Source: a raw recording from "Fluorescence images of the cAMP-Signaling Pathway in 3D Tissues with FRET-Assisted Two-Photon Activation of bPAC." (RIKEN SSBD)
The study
2pabPAC joins the light-activated adenylyl cyclase bPAC to mTFP1, a two-photon antenna meant to pass energy to bPAC by FRET. It is tested in MDCK cysts and in the liver of mice carrying the PKA sensor Booster-PKA.

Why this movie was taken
It is one of several liver trials with 2pabPAC, collected alongside trials with the Y72L mutant for comparison; some trials may reuse a mouse. Cells are hepatocytes, in vivo (inferred). Left: sensor brightness (grey). Right: same field, smoothed acceptor/donor ratio over the baseline median, shaded by brightness, from blue (0.85) through cyan, green and yellow to red (1.45 or more); higher means more PKA activity. Two-photon imaging at 1040 nm, mean of 5 central planes 2 µm apart, 0.530 µm/pixel. There are 17 frames: 5 baseline (0-121 s), a black pause frame, 5 after local two-photon stimulation (210-331 s), a black frame, and 5 after whole-field one-photon light (390-510 s; mercury lamp, inferred), about every 30 s within runs. Light is inferred to fall in the unfilmed pauses; exact times, doses and targets are unknown. Motion and bleaching are uncorrected, so the ratio may drift slowly.

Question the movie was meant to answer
Does PKA activity change after local two-photon stimulation and after whole-field light, and if so, in which cells?

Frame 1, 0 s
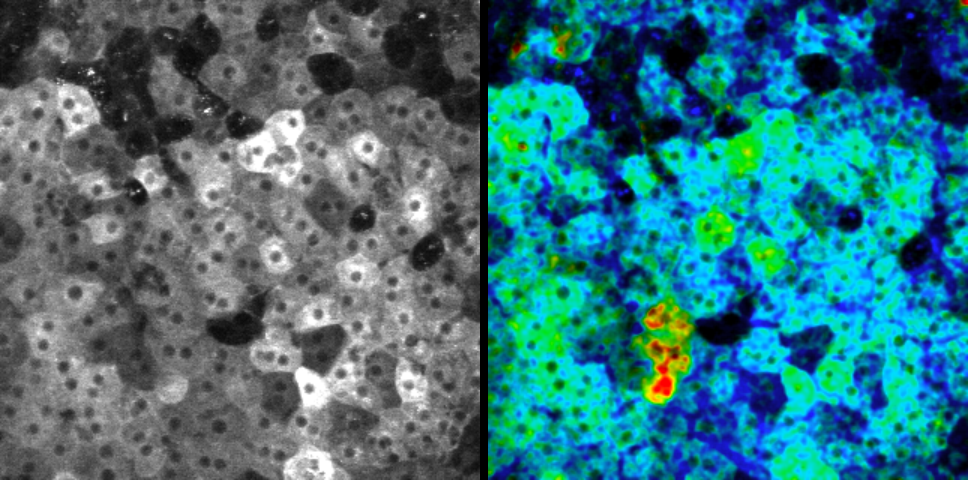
Hepatocytes fill this field of living liver, packed as polygonal cells, many with two nuclei, which stand out as dark discs because Booster-PKA is mostly cytoplasmic. In liver generally, fasting hormones such as glucagon raise cAMP, which frees PKA's catalytic subunits to drive glycogen breakdown and glucose output; phosphodiesterases and phosphatases reverse the signal. When PKA phosphorylates the sensor, it folds and FRET rises. The experiment bypasses the hormone receptor: light should make bPAC synthesise cAMP directly, with mTFP1 gathering two-photon energy for it, but only in cells carrying 2pabPAC.

Before any deliberate stimulation, most hepatocytes sit at a fairly uniform low ratio, consistent with low basal PKA activity. A tight cluster of adjoining cells beside a dark gap is already strongly elevated, and a few scattered cells are modestly so. Only the cluster's lowest cell is brighter than its neighbours in the sensor channel; the others are ordinary, so expression level alone does not explain the cluster's ratio. These cells may carry 2pabPAC and make cAMP through dark activity, which in neurons is enough to raise resting Booster-PKA FRET (PMC8522238), or through stray light. Autofluorescence or signal bleed-through could also raise the ratio, and one frame cannot separate these. Very dark areas are probably vessels or cells with little sensor, so their ratios are unreliable.

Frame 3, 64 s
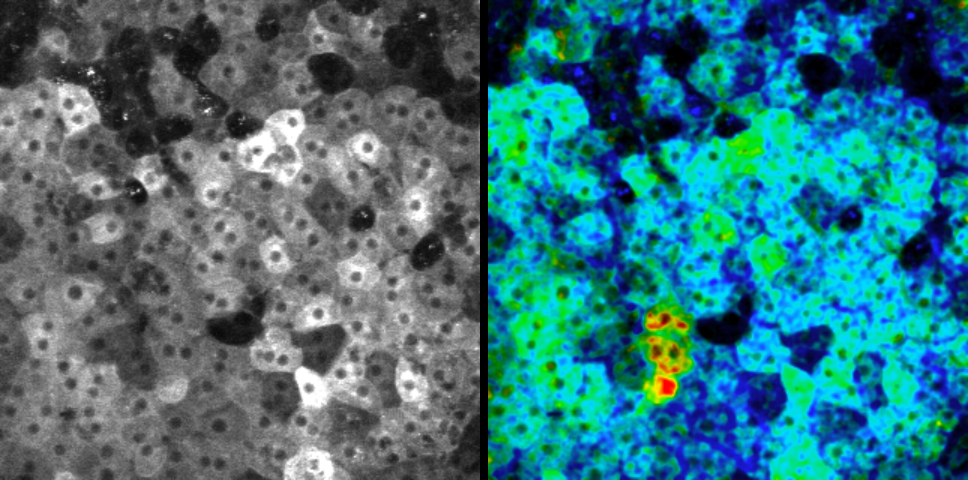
PKA activity holds steady in most hepatocytes over this first minute: they keep their low ratio, and the same adjoining cells beside the dark gap stay high. Two moderately elevated cells near the middle of the field behave differently. They lose about a third of their excess (ratio about 1.15 to 1.09), several times the frame-to-frame noise, while a third elevated cell just above them barely moves. PKA was therefore probably already switching off in those two, perhaps after light reached them before recording; drift shared by the whole field would not single them out. The 1040 nm scanning is not visibly driving cAMP up from frame to frame. That is expected, since Booster-PKA's orange and red fluorophores are excited at this wavelength, whereas bPAC responds to blue light and mTFP1 is best excited at shorter two-photon wavelengths.

The high cluster keeps sharp borders with its neighbours. Hepatocytes are coupled by gap junctions that can pass cAMP (PMC3887319), so if cAMP is raised there, phosphodiesterases probably confine it. A fixed signal unrelated to PKA, such as autofluorescence or bleed-through, would look equally stable, so the cluster's cause remains open.

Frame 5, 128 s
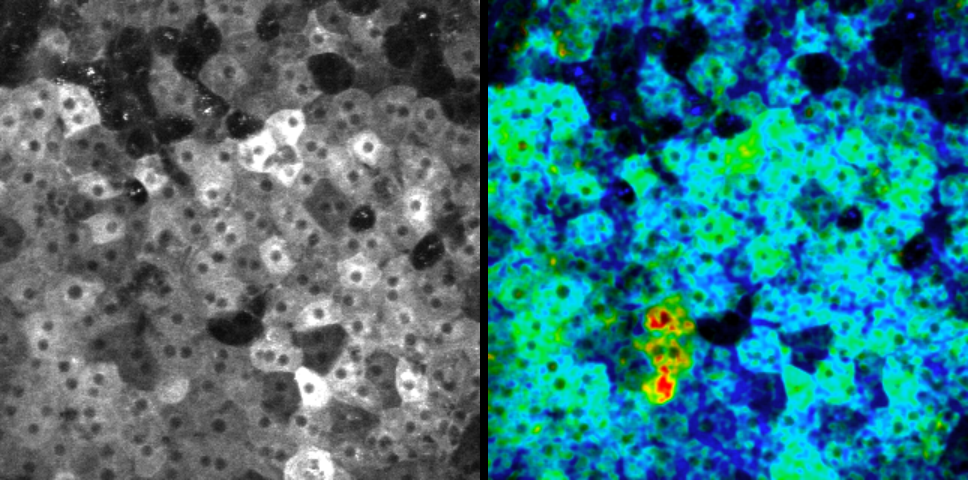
Basal PKA activity stays low and steady in most hepatocytes to the end of the baseline, and the same adjoining cells beside the dark gap remain high with no spread into their neighbours. The two fading cells toward the middle of the field have now lost nearly half of the excess they showed at the start, while the elevated cell just above them and the field as a whole hold steady. This is more than shared drift or bleaching, and it fits PKA resetting after an unfilmed earlier activation, whose cause is unknown.

The cluster is far more stable: its lowest cell does not clearly change and its upper cells fall only slightly. That narrows its explanations a little. In other work bPAC's lit state decays with a time constant of about 10 s, and after brief light on a bPAC relative, neurons returned cAMP to baseline within seconds and PKA over about ten minutes (PMC8522238). A brief exposure before recording should therefore be visibly fading, as in the two mid-field cells. Continuing cAMP synthesis, perhaps from dark activity or ongoing stray light, fits the cluster better, as does a fixed optical offset.

Any response to the coming stimulation must exceed this baseline variation, and the cluster, already near the top of the display range, has little room to show one.

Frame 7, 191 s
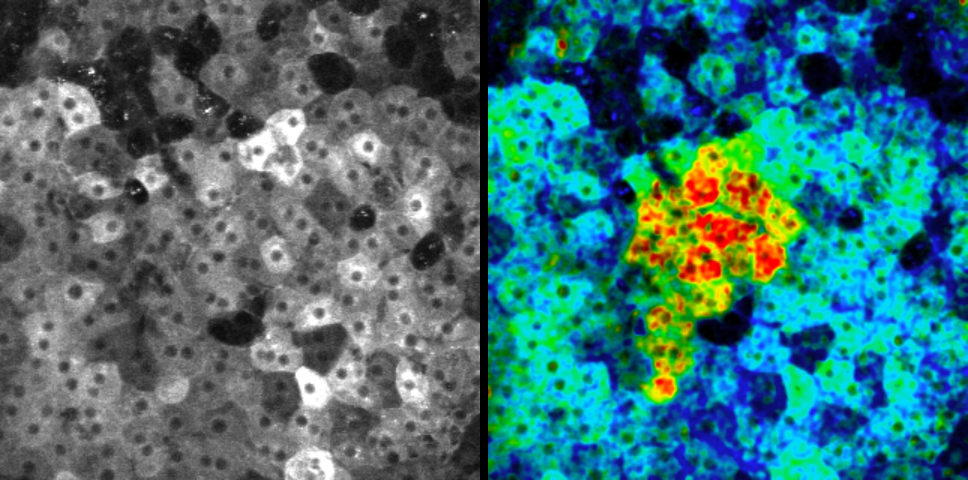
PKA has switched on in a compact block of a dozen or more adjoining hepatocytes, roughly 90 µm across, most of which read low at baseline. This fits two-photon light activating 2pabPAC during the pause, raising cAMP and freeing PKA's catalytic subunits to phosphorylate the sensor. The rise itself was not filmed, so its speed is unknown. Cell shape does not change, arguing against gross damage, but sensor brightness drops by about 8% in the block and hardly at all elsewhere, as donor quenching by FRET or local bleaching could both produce. In two companion trials with the Y72L antenna mutant, local two-photon stimulation produced no comparable block, at most a faint rise in a few cells. That favours antenna-driven signalling over a bleaching artefact, as far as the light doses match.

The active region's edge often follows cell borders, and levels differ from cell to cell, probably reflecting unequal 2pabPAC, light dose or cAMP breakdown. The two fading mid-field cells lie inside the block and switch on strongly; the steady elevated cell above them lies at its rim and barely responds. Intermediate cells at the rim may be partly lit or receiving cAMP through gap junctions. Distant hepatocytes stay low, so any cAMP spread is short-range so far.

The original cluster, now adjoining this region, reads essentially as it did at the end of the baseline, so this light neither raised nor lowered it measurably.

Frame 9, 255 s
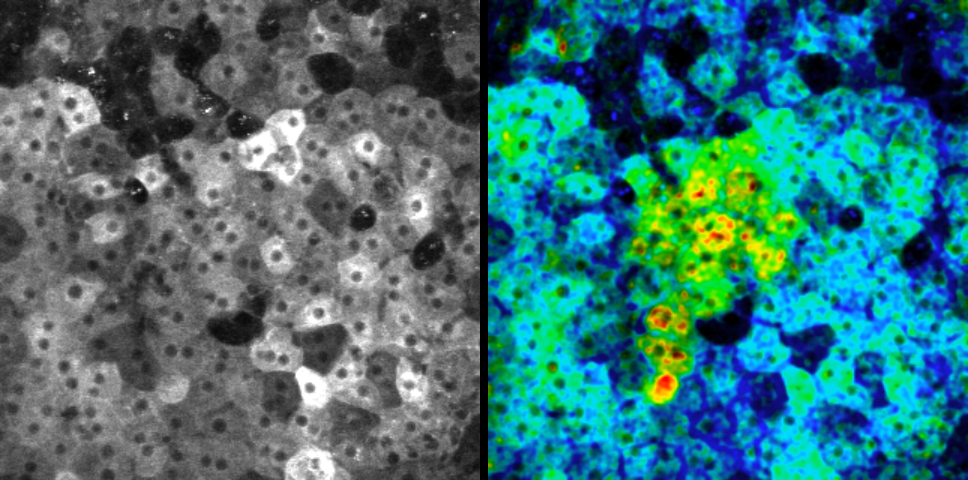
PKA signalling is switching off in the light-activated block: nearly all its hepatocytes lose ratio steadily over about a minute, many falling from near the top of the display to intermediate levels, still above baseline. On average the block has given up a little over a third of its rise. This fits bPAC returning to its dark state, phosphodiesterases clearing cAMP and phosphatases resetting the sensor; these frames cannot say which step sets the pace. The decline during continued 1040 nm scanning also suggests that imaging does not sustain activation. The block's lost sensor brightness partly returns as its ratio falls, as expected if FRET had been quenching the donor. Because bleaching is not normally reversible, the recovery favours a real PKA response over a bleaching artefact.

The block dims in place: a few central cells stay highest, and hepatocytes beyond the rim do not rise. No wave of PKA activity travels outward, although cAMP leaking below the sensor's threshold would go unseen.

The original cluster barely changes while the block beside it falls. That points to continuing cAMP synthesis there or to a fixed optical offset.

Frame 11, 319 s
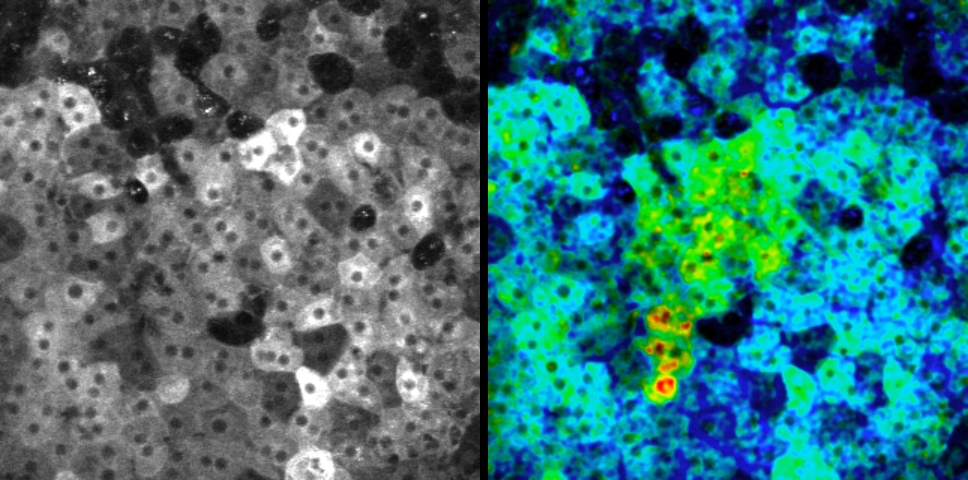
The light-activated hepatocytes keep switching PKA off: the block falls to intermediate levels across this minute, with most of the last very high cells joining the decline. It still keeps nearly half of the rise seen in its first frame, so it has not reached baseline. In other work bPAC's lit state lasts only tens of seconds, so at least two minutes after the light, new cAMP synthesis is probably small. The lingering signal more likely reflects cAMP still being cleared, or phosphatases slowly resetting the sensor.

Recovery is uneven. One cell near the block's lower edge, which also peaked lower than its neighbours, has fallen to about a third of its rise, while the cell beside it keeps about half. Gap-junction exchange, if present, therefore does not fully even out their PKA states. Differing phosphodiesterase activity or initial cAMP load could explain this. Surrounding hepatocytes still show no outward wave.

The original cluster remains high while the adjoining block fades, so its signal does not depend on this stimulation; ongoing cAMP production and an optical offset both remain possible.

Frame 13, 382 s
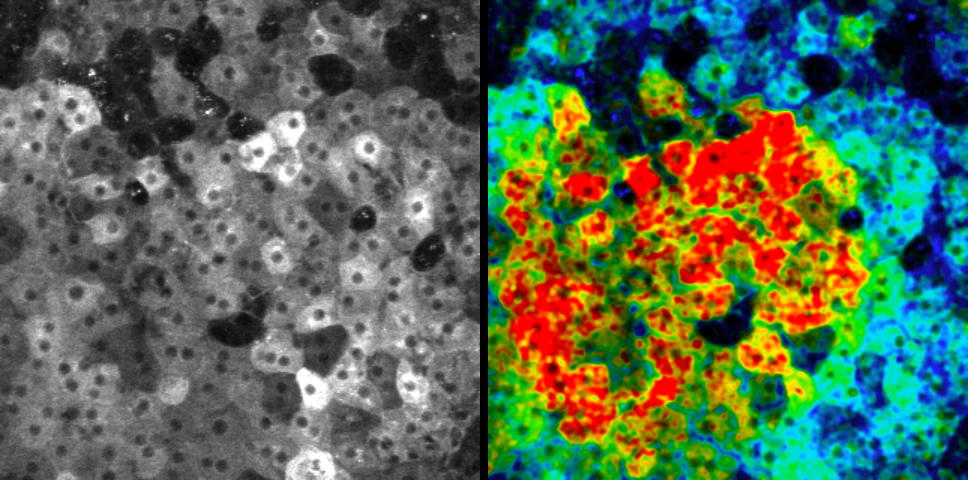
Whole-field light has switched on PKA in many more hepatocytes, over a rounded territory more than 200 µm across that runs out of the field on two sides. The earlier two-photon block rises again to near the top of the display, so its cells can be restimulated, and many cells that stayed low after the first light are now strongly active. The two-photon response was therefore probably confined by where light landed rather than by which cells carry 2pabPAC.

Hepatocytes beyond the curved edge mostly stay low although many carry plenty of sensor, and the response weakens in the cells along that edge. Off-centre or limited illumination would explain that shape, though patchy 2pabPAC could contribute; in companion trials the same kind of light raised PKA across most of the field. A few isolated cells above the main territory also rise. Within it, neighbours differ sharply, probably through unequal 2pabPAC or cAMP breakdown. Cells with dim sensor, including a group beside the original cluster, tend to rise least, which may reflect lower expression of both constructs or a weaker reading. The rise went unfilmed, so local cAMP spread remains possible, as does lamp bleaching that raises the ratio.

The original cluster no longer stands out. Its lowest cell and the pair of nuclei just above it rise further, suggesting cAMP responsiveness despite the high baseline, while its topmost cells change little.

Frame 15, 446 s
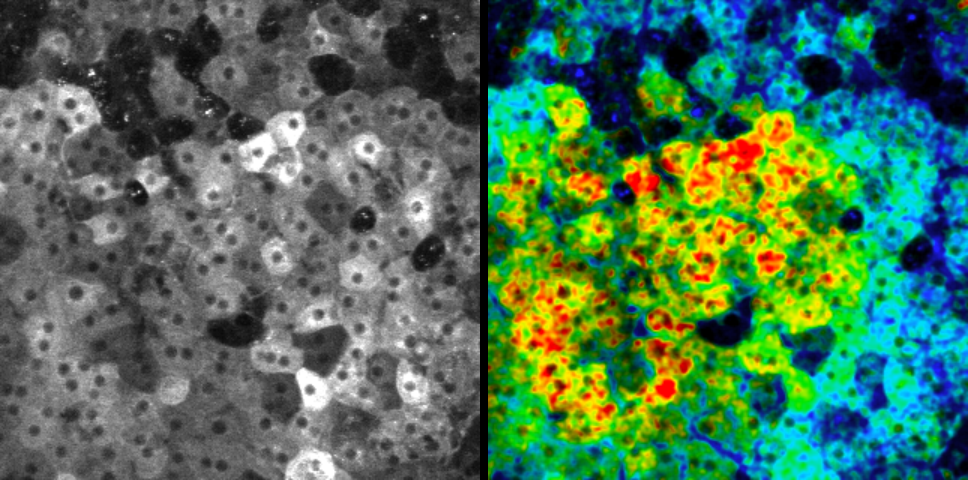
The liver cells are switching PKA off again after the whole-field light. Across the activated territory, ratios fall from the top of the display to intermediate levels within about a minute, still well above baseline. The pace broadly resembles the decline after two-photon light, as expected if bPAC's dark return, phosphodiesterases and phosphatases reset the pathway however it was triggered. This reversal also weakens lamp bleaching as the main cause of the 382 s rise.

Hepatocytes toward the right and lower-right rim were mostly below the top of the display already at 382 s, and the few that reached it have left by 414 s, while many in the upper group do so only later. The rim cells thus made a smaller response, probably because they received less light or made less cAMP, and need not be resetting faster; clipping at the display maximum hides the start of the fall in the strongest cells. Hepatocytes outside stay low, with no outward wave of PKA activity.

The original cluster beside the dark gap stays high and stands out again as neighbours fade, consistent with its persistent baseline elevation.

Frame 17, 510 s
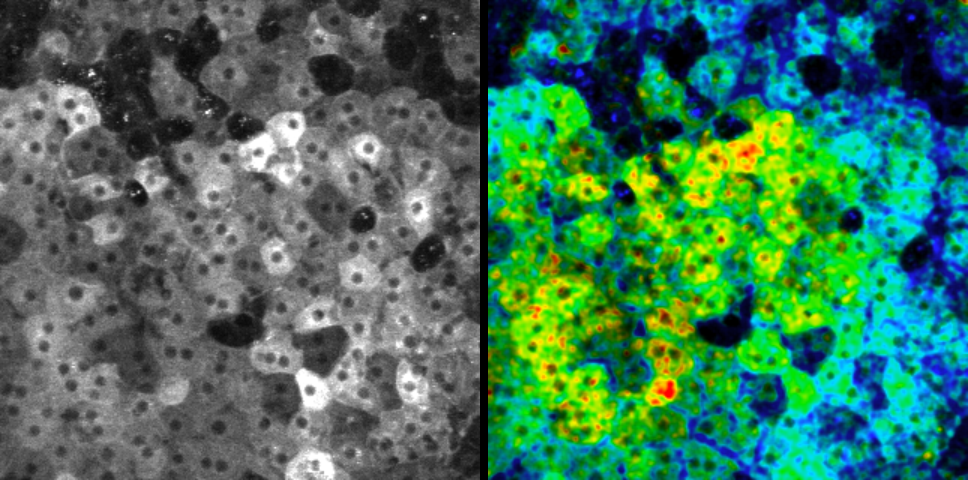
PKA activity keeps falling throughout the whole-field-activated territory, and by 510 s nearly all its hepatocytes have left the top of the display, though most remain intermediate. The territory as a whole keeps about half of the rise seen at 382 s, so about two minutes after this run began, cAMP clearance and sensor dephosphorylation are still incomplete, as they were after two-photon light. Most cells keep a similar fraction of their rise, which suggests that they reset at similar rates. The small group below the upper dark areas that still reads highest probably does so mainly because it rose furthest, and one of its cells was already elevated at baseline. The low cells at the far upper left had hardly responded to the light, so they are not fast recoverers. Hepatocytes beyond the right-hand border stay low, so the territory fades in place without an outward wave.

The original cluster again stands out. Its upper cells are back near their level before this light, and its lowest cell remains close to maximum, which fits a light response on top of a persistent high baseline of unknown cause.

Both stimuli were thus followed by reversible PKA activation, first in a local block and then more widely. This movie alone cannot show that mTFP1 FRET caused the two-photon response, but two Y72L companion trials responded to whole-field light and showed at most a faint local two-photon response, which supports a role for the antenna.

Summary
In liver, cAMP frees PKA's catalytic subunits, and phosphodiesterases and phosphatases reverse the signal. Here 2pabPAC should let light replace the hormone, with Booster-PKA reporting the resulting PKA activity. Through baseline (0-128 s), most hepatocytes held a low, steady ratio under 1040 nm scanning, apart from a persistently high cluster beside a dark gap and a few modestly elevated cells, two of which were already fading. After local two-photon light, a block of adjoining hepatocytes about 90 µm across was active at 191 s, then declined, keeping nearly half of its rise at 319 s. After whole-field light, a territory more than 200 µm across and cut off by the field was active at 382 s, including the earlier block, and it kept about half of its rise at 510 s. Both rises occurred unfilmed. Each territory faded in place without a visible outward wave. Incomplete recovery probably reflects remaining cAMP, slow sensor dephosphorylation, or both; these frames cannot separate them. In neurons, PKA reporting took about ten minutes to reset after brief light on a bPAC relative although cAMP fell within seconds (PMC8522238), which makes slow resetting downstream of cAMP plausible.

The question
Answered for the two responses, less so for their cause. PKA activity rose after both stimuli: in a compact block of hepatocytes after two-photon light (191 s against 128 s, still clear at 255 s), and in many more after whole-field light (382 s). Hepatocytes beyond each territory stayed mostly low. Because many cells silent after the first light responded to the second, the two-photon response was probably limited by where light landed. The declines at 191-319 s and 382-510 s, with the block's lost sensor brightness partly returning after two-photon light, favour reversible signalling over bleaching. Two Y72L companion trials responded to whole-field light but showed at most a faint local two-photon rise, while three other 2pabPAC trials showed a clear local block; this supports mTFP1's role, although doses and targets may differ. The movie does not establish exact targets, rise kinetics or relative strength, since many ratios clip.

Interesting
1. The cluster beside the dark gap is high before stimulation, and its lowest and middle cells rise further at 382 s. High basal cAMP from 2pabPAC dark activity is possible, since bPAC raises resting PKA activity in neurons (PMC8522238), but so is an optical offset. Confidence is low. A PKA inhibitor, a phosphorylation-dead sensor and mTFP1 imaging would separate these.

2. Two cells modestly elevated at 0 s lost nearly half of their excess before any deliberate stimulation, and both lie within the later two-photon block. Their PKA was probably resetting after an unrecorded event, perhaps aiming or test light in the same spot, rather than being held up by dark activity. This is tentative. A third elevated cell at the block's rim stayed steady through baseline, barely responded to two-photon light and reached the top of the display after whole-field light, so elevation at baseline has more than one cause. A longer baseline with the light history logged would test it.

3. Activation does not visibly spread, although hepatocytes generally share gap junctions that can pass cAMP (PMC3887319), and some neighbours in the two-photon block recover unevenly. Phosphodiesterases may keep cAMP local. I am fairly confident of the lack of spread, less so of the uneven recovery, and not of the cause. Single-cell stimulation with a cAMP sensor, with and without phosphodiesterase or gap-junction blockers, would test it.

